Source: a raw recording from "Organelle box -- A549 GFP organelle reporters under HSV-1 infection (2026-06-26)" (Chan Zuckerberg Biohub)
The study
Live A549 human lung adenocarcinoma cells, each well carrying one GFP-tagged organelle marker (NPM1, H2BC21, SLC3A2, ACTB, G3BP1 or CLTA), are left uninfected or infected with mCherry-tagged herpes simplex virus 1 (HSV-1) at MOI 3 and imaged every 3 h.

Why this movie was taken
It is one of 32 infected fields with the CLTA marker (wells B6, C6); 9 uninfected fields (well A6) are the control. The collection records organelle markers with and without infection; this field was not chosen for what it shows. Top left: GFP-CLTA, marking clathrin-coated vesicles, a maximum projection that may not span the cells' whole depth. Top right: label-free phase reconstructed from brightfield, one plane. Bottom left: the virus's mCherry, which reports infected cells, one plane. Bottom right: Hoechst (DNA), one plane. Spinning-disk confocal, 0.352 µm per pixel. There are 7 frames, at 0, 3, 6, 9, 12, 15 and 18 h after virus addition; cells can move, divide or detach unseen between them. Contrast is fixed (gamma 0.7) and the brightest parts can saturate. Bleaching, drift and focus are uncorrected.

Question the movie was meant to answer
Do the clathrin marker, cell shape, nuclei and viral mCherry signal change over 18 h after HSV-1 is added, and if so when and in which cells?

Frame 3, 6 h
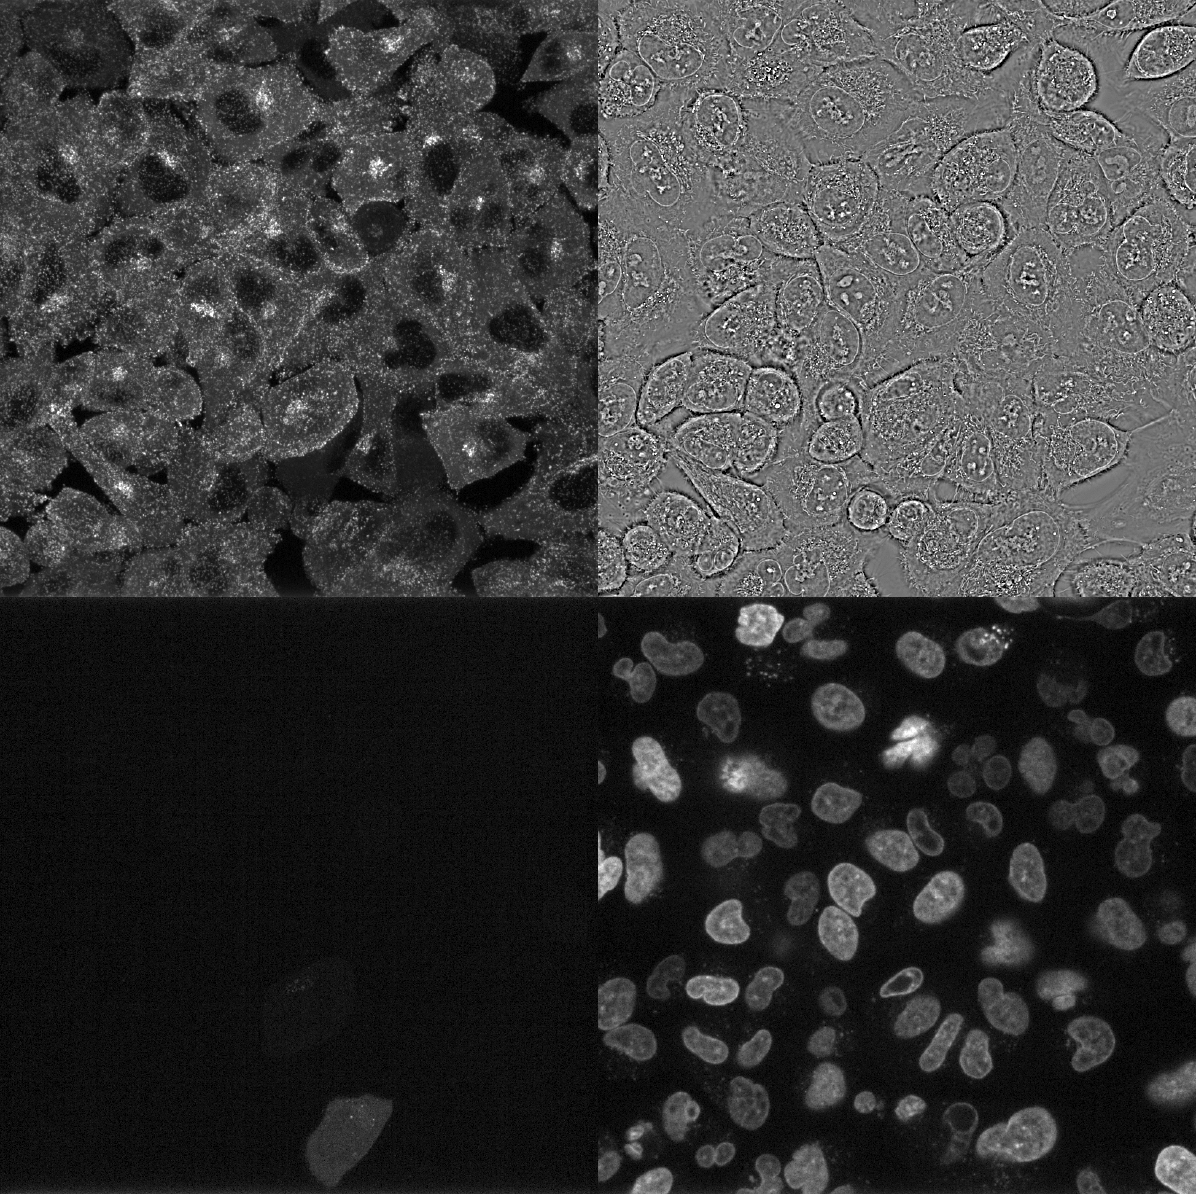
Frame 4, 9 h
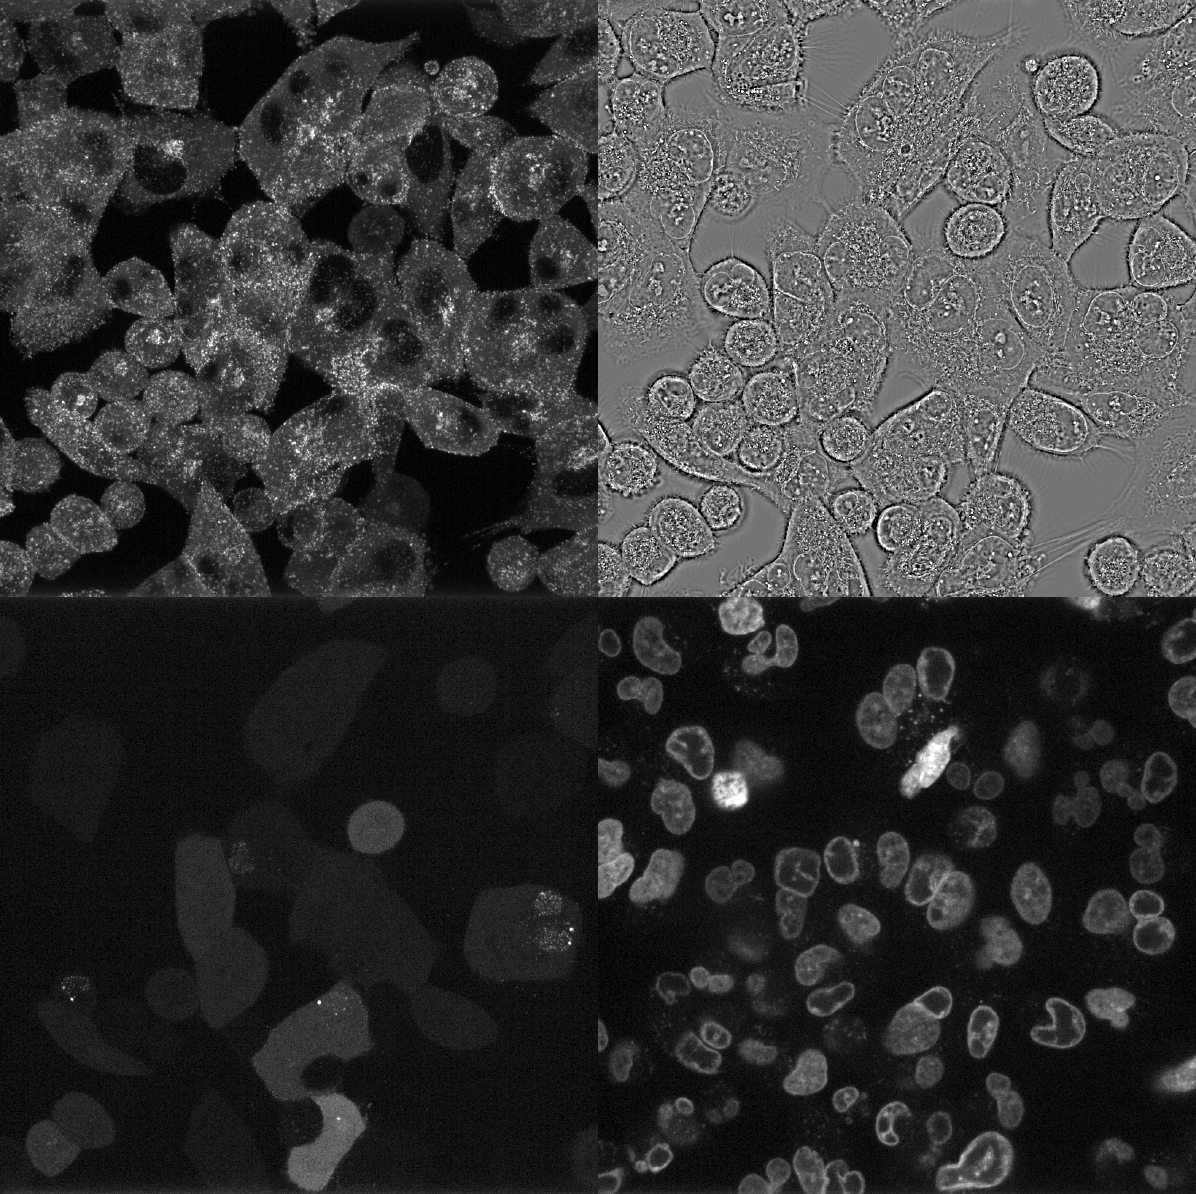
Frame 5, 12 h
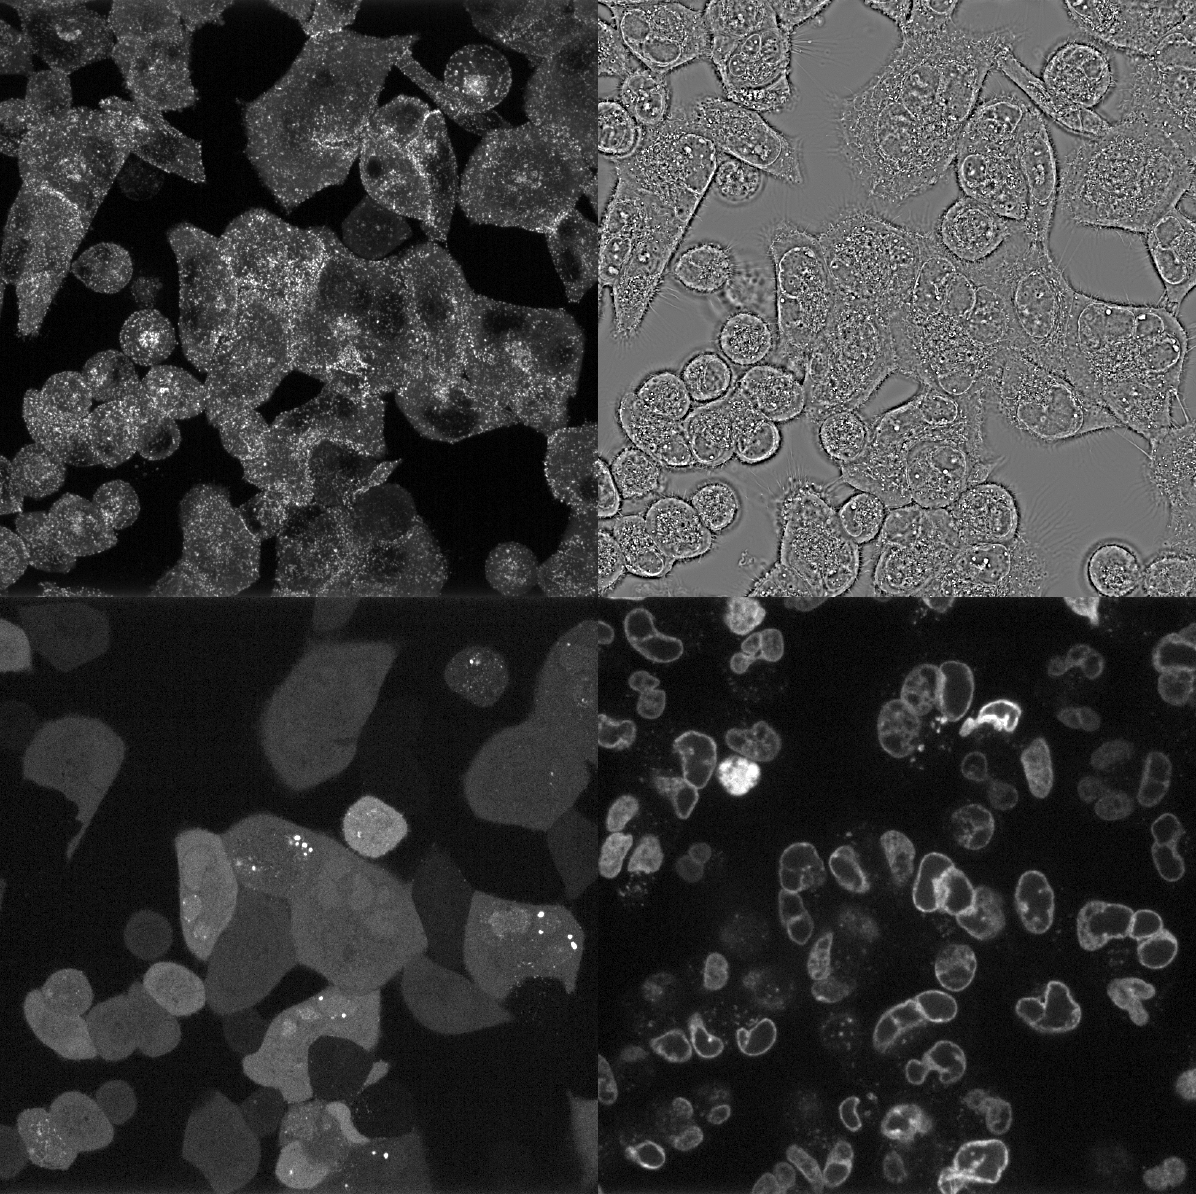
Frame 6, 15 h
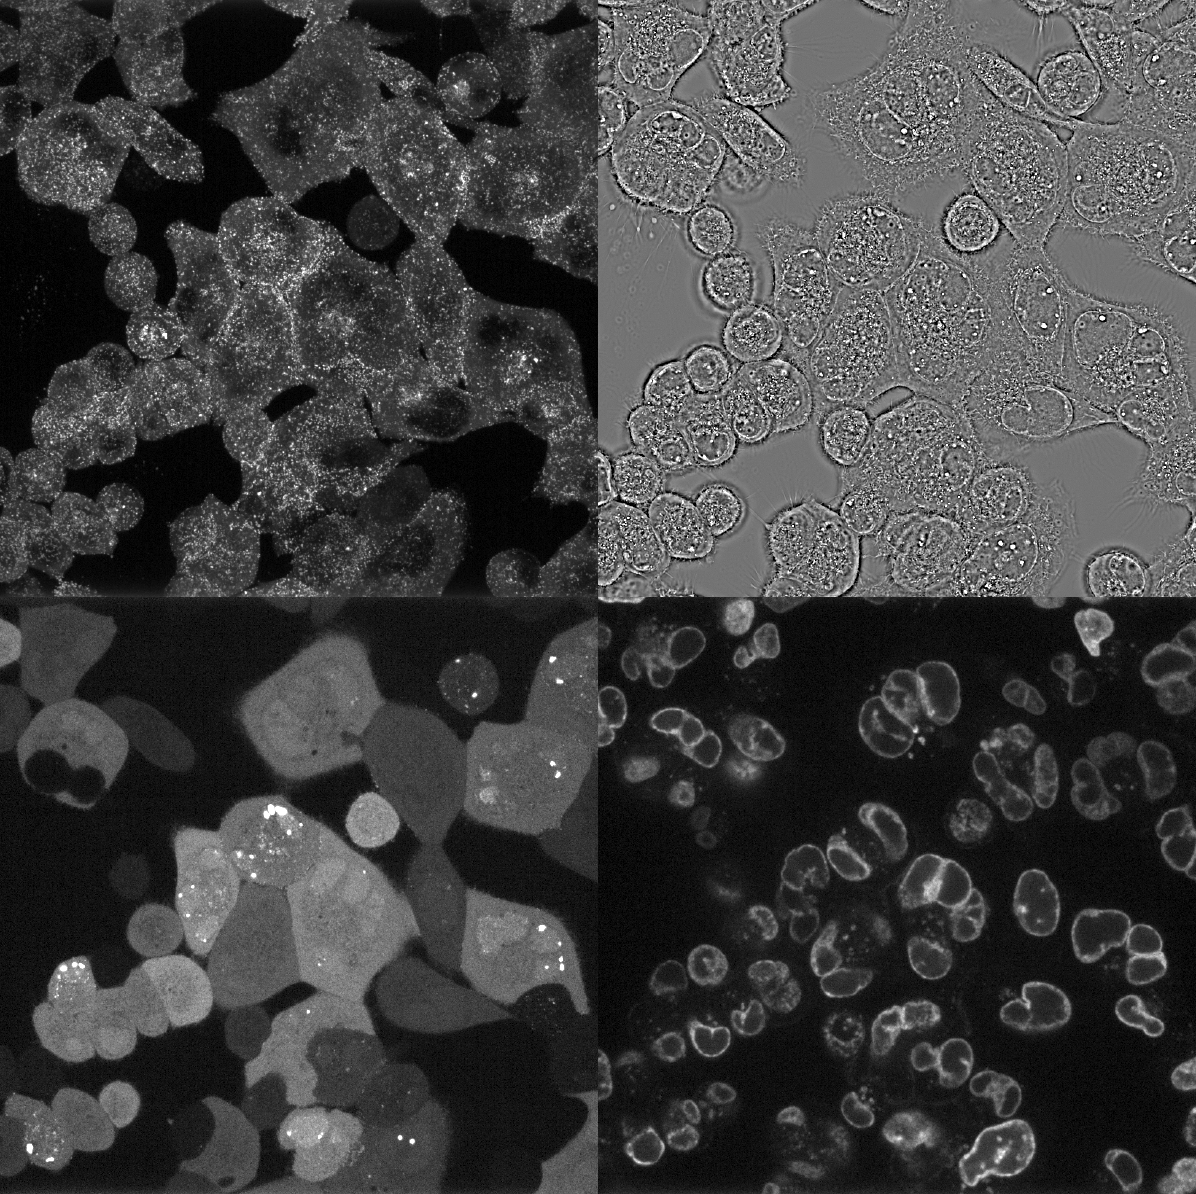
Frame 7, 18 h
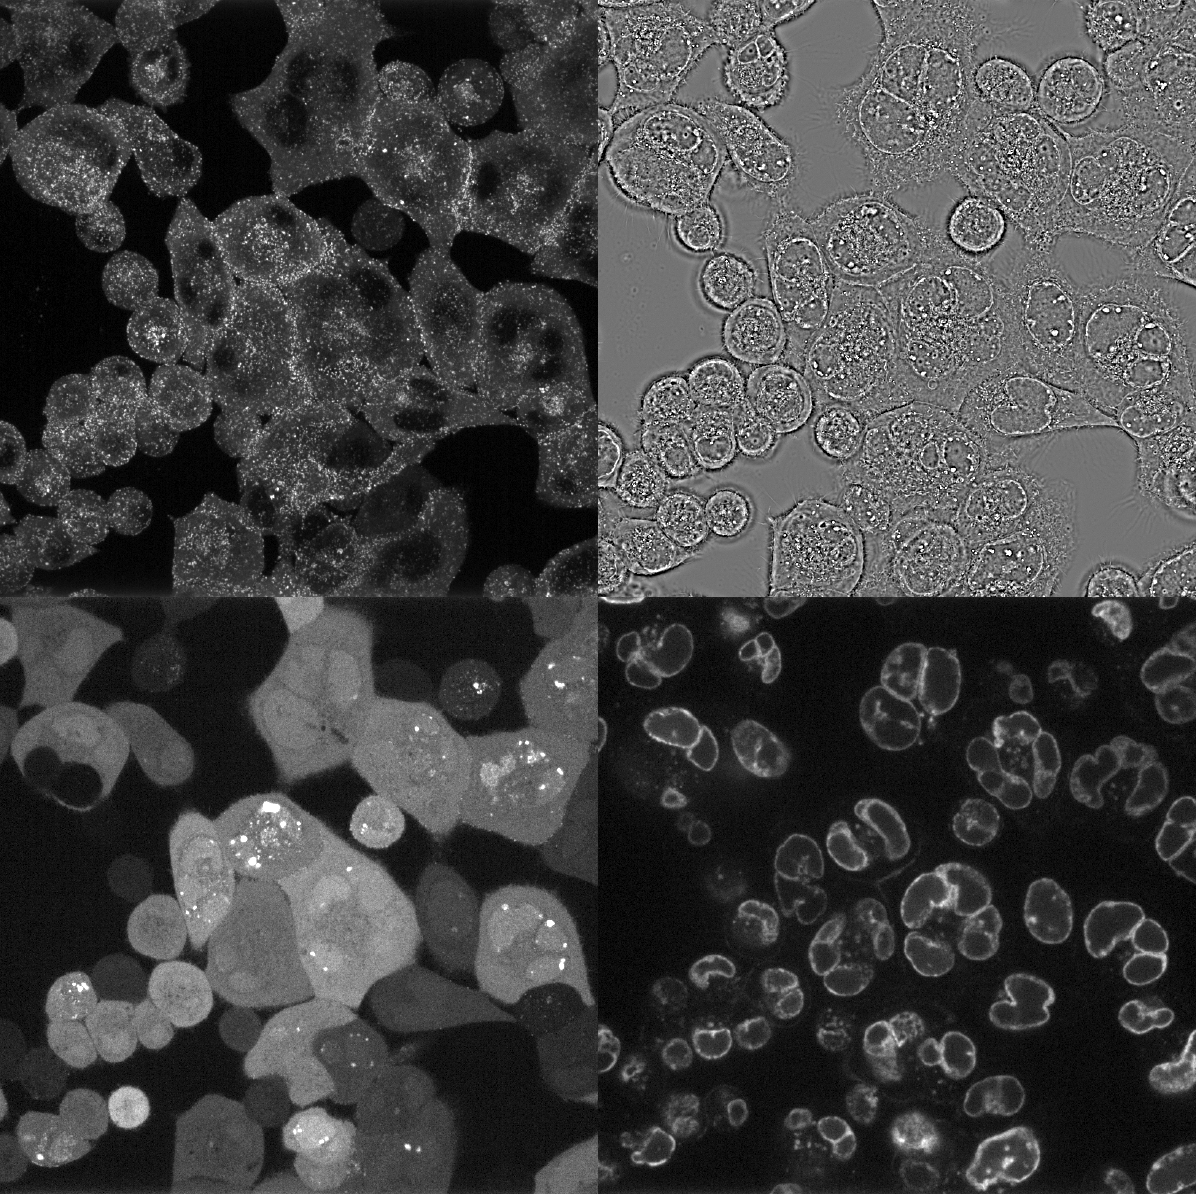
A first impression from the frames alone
Viral protein follows two orders: nuclear puncta first, or diffuse first and puncta later. Some cells show puncta over hollow nuclei at their first detectable mCherry, while others fill evenly and gain bodies 3-6 h or more later. If the fusion is on a capsid protein, early puncta could be assembly sites or aggregates, and the split could reflect genome dose, replication timing or cell state. The pattern is visible; the cause is inferred, and the tagged protein is not stated.

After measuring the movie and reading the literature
Herpes dots: order of appearance stays unresolved
Some herpes-infected cells show red dots when first seen and others first glow evenly, but the cell offered as the best 'dots first' example was already glowing evenly three hours earlier, and pictures every three hours in one plane cannot tell whether there are really two orders.

The claim needs denser imaging, mCherry z-stacks and a known tag. None is available, so the order of events cannot be decided here.

As HSV-1 replicates, host DNA is pushed to the nuclear rim and nuclei look hollow (established knowledge). The first reader saw mCherry dots over hollow nuclei in some cells, even fill in others, and proposed two orders.

Both appearances are real. Dots were called in 0 of 239 nuclei in one uninfected field and in 17 of 90 to 70 of 214 mCherry-positive nuclei from 9 to 18 h in four infected fields from two wells. Large bodies coincide with phase-bright spots.

The main example fails, 1 of 1. That cell was evenly fluorescent without dots at 6 h, 6.7 noise units above background when no null disc of 1,188 exceeded 2.9 (also 14, 36). By 9 h three nuclei shared its outline, two dotted and one not. Fusion with a flat neighbour is inferred, not seen.

Other cells leave dots-first open. Among 42 nucleus tracks punctate by first detection with an earlier frame, 14 already had signal in that frame and 28 did not. One main-movie cell had three specks at 9 h without clear even signal (z=1.9), then twelve with even signal at 12 h. A second, in well C6, had eight specks with faint even signal. Both touch bright cells, so the specks may be new protein, particles from a neighbour or an overlapping edge; none was tested.

A lasting difference is also possible. Of 40 tracked nuclei hollow and bright for at least three frames, 24 never had dots and 10 always did. Nuclei sharing a cytoplasm agreed more than chance: 33 mixed pairs of 171 against 45.6 expected. This counts against a decision made nucleus by nucleus, despite the flagship cell. Hollowness and brightness predict dots weakly. Genome dose, virus stock and focus were not tested. Single planes can hide dots, 3 h gaps can suggest an order, and bright bodies saturate.

The record names neither tag nor strain and has no paper. The nearest paper opened, PMC3432071, found VP26 nuclear aggregates in 25% of fixed Vero nuclei at 6 h and 70% at 10 h for one GFP fusion. That is a resemblance and does not identify this tag. Onset differing by more than 3 h between cells and mixed stages at one time are published. What is left as new is a live description in A549. I score it low: real dots, a failed main example and an unresolved order.

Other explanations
1. Lasting difference between cells (genome dose, mixed stock, aggregation-prone tag), about 20%. For: 24/40 never, 10/40 always; punctate state kept in 87/112 steps, gained in 74/485; one other2 cell smooth and hollow to 18 h; nuclei in one cytoplasm agree more than chance: 33 mixed pairs of 171 vs 45.6 expected, p=0.006. Against: 25 tracks change from diffuse to punctate; dose and stock unmeasured.
2. True puncta-first in some cells, about 20%. For: 28 of 42 tracks; the main-movie speck cell. Against: 3 h gap; flagship goes the other way. Specks in dark cells beside bright ones could instead be particles from the neighbour or its overlapping edge; untested.
3. Focus or detection limit makes false diffuse cells, about 10% as main cause: main 18 h calls fall from 29 to 12 as z rises from 6 to 15; one plane only. Against: smooth nuclei stay smooth over frames.
Bleed-through, dirt or autofluorescence alone: not supported, 0/239 control nuclei.

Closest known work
PMC3432071 (opened in part), nearest: tagged VP26; fixed Vero nuclei at MOI 10 sorted into none, single, grainy and aggregate over 4-12 h; for one GFP fusion aggregates in 25% of nuclei at 6 h and 70% at 10 h; in RPE cells examined by EM the aggregates contained no capsids. Same: nuclear foci in a rising fraction and mixed cells. Differs: known tag, fixed cells, no first-signal tracking. PMC7948757 (opened in part): live HSV-1 at MOI 3, several stages present at each time; ICP0/gC and VP26/gM reporters, HFF cells. PMC5671993 (opened in part): mCherry-NLS onset differs by more than 3 h between Vero cells. PMC12716837 (opened in part): nuclear eYFP-VP26, U2OS, 16 h. PMC8537622, PMC10675736: abstract openings only, herpesvirus cell fusion. Left as new: only a live description of mixed first appearances in A549 with an unnamed tag.

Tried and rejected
Withdrawn from my first draft: that diffuse signal accompanied dots in every inspected case (it rested on eight chosen events; a check gives a counter-example), and that puncta are decided per nucleus within one cytoplasm (mixed pairs are rarer than chance, p=0.006). In the 33 mixed pairs the punctate nucleus was more hollow in 20 (p=0.026, not independent), and the pair test missed the flagship pair and every mixed pair at 9 h.
Puncta following brightness or hollowness: AUC 0.54-0.63 for hollowness, 0.54-0.67 for brightness at 9-18 h; matched for brightness, hollowness differs only at 100-400 units (p=0.0018; p=0.095 and 0.92 below); nuclei with >=3 peaks are more hollow (p=0.018). At first detection neither differs (p=0.10, 0.47).
Data handling: Hoechst and mCherry are one plane, so averaging or projection cannot create puncta, but missed planes can hide them; gamma and fixed contrast lower faint-signal sensitivity and saturate bodies; 3 h gaps can create an apparent order. Segmentation splits touching nuclei and skips edges. The other 28 infected and 8 uninfected fields were not examined.

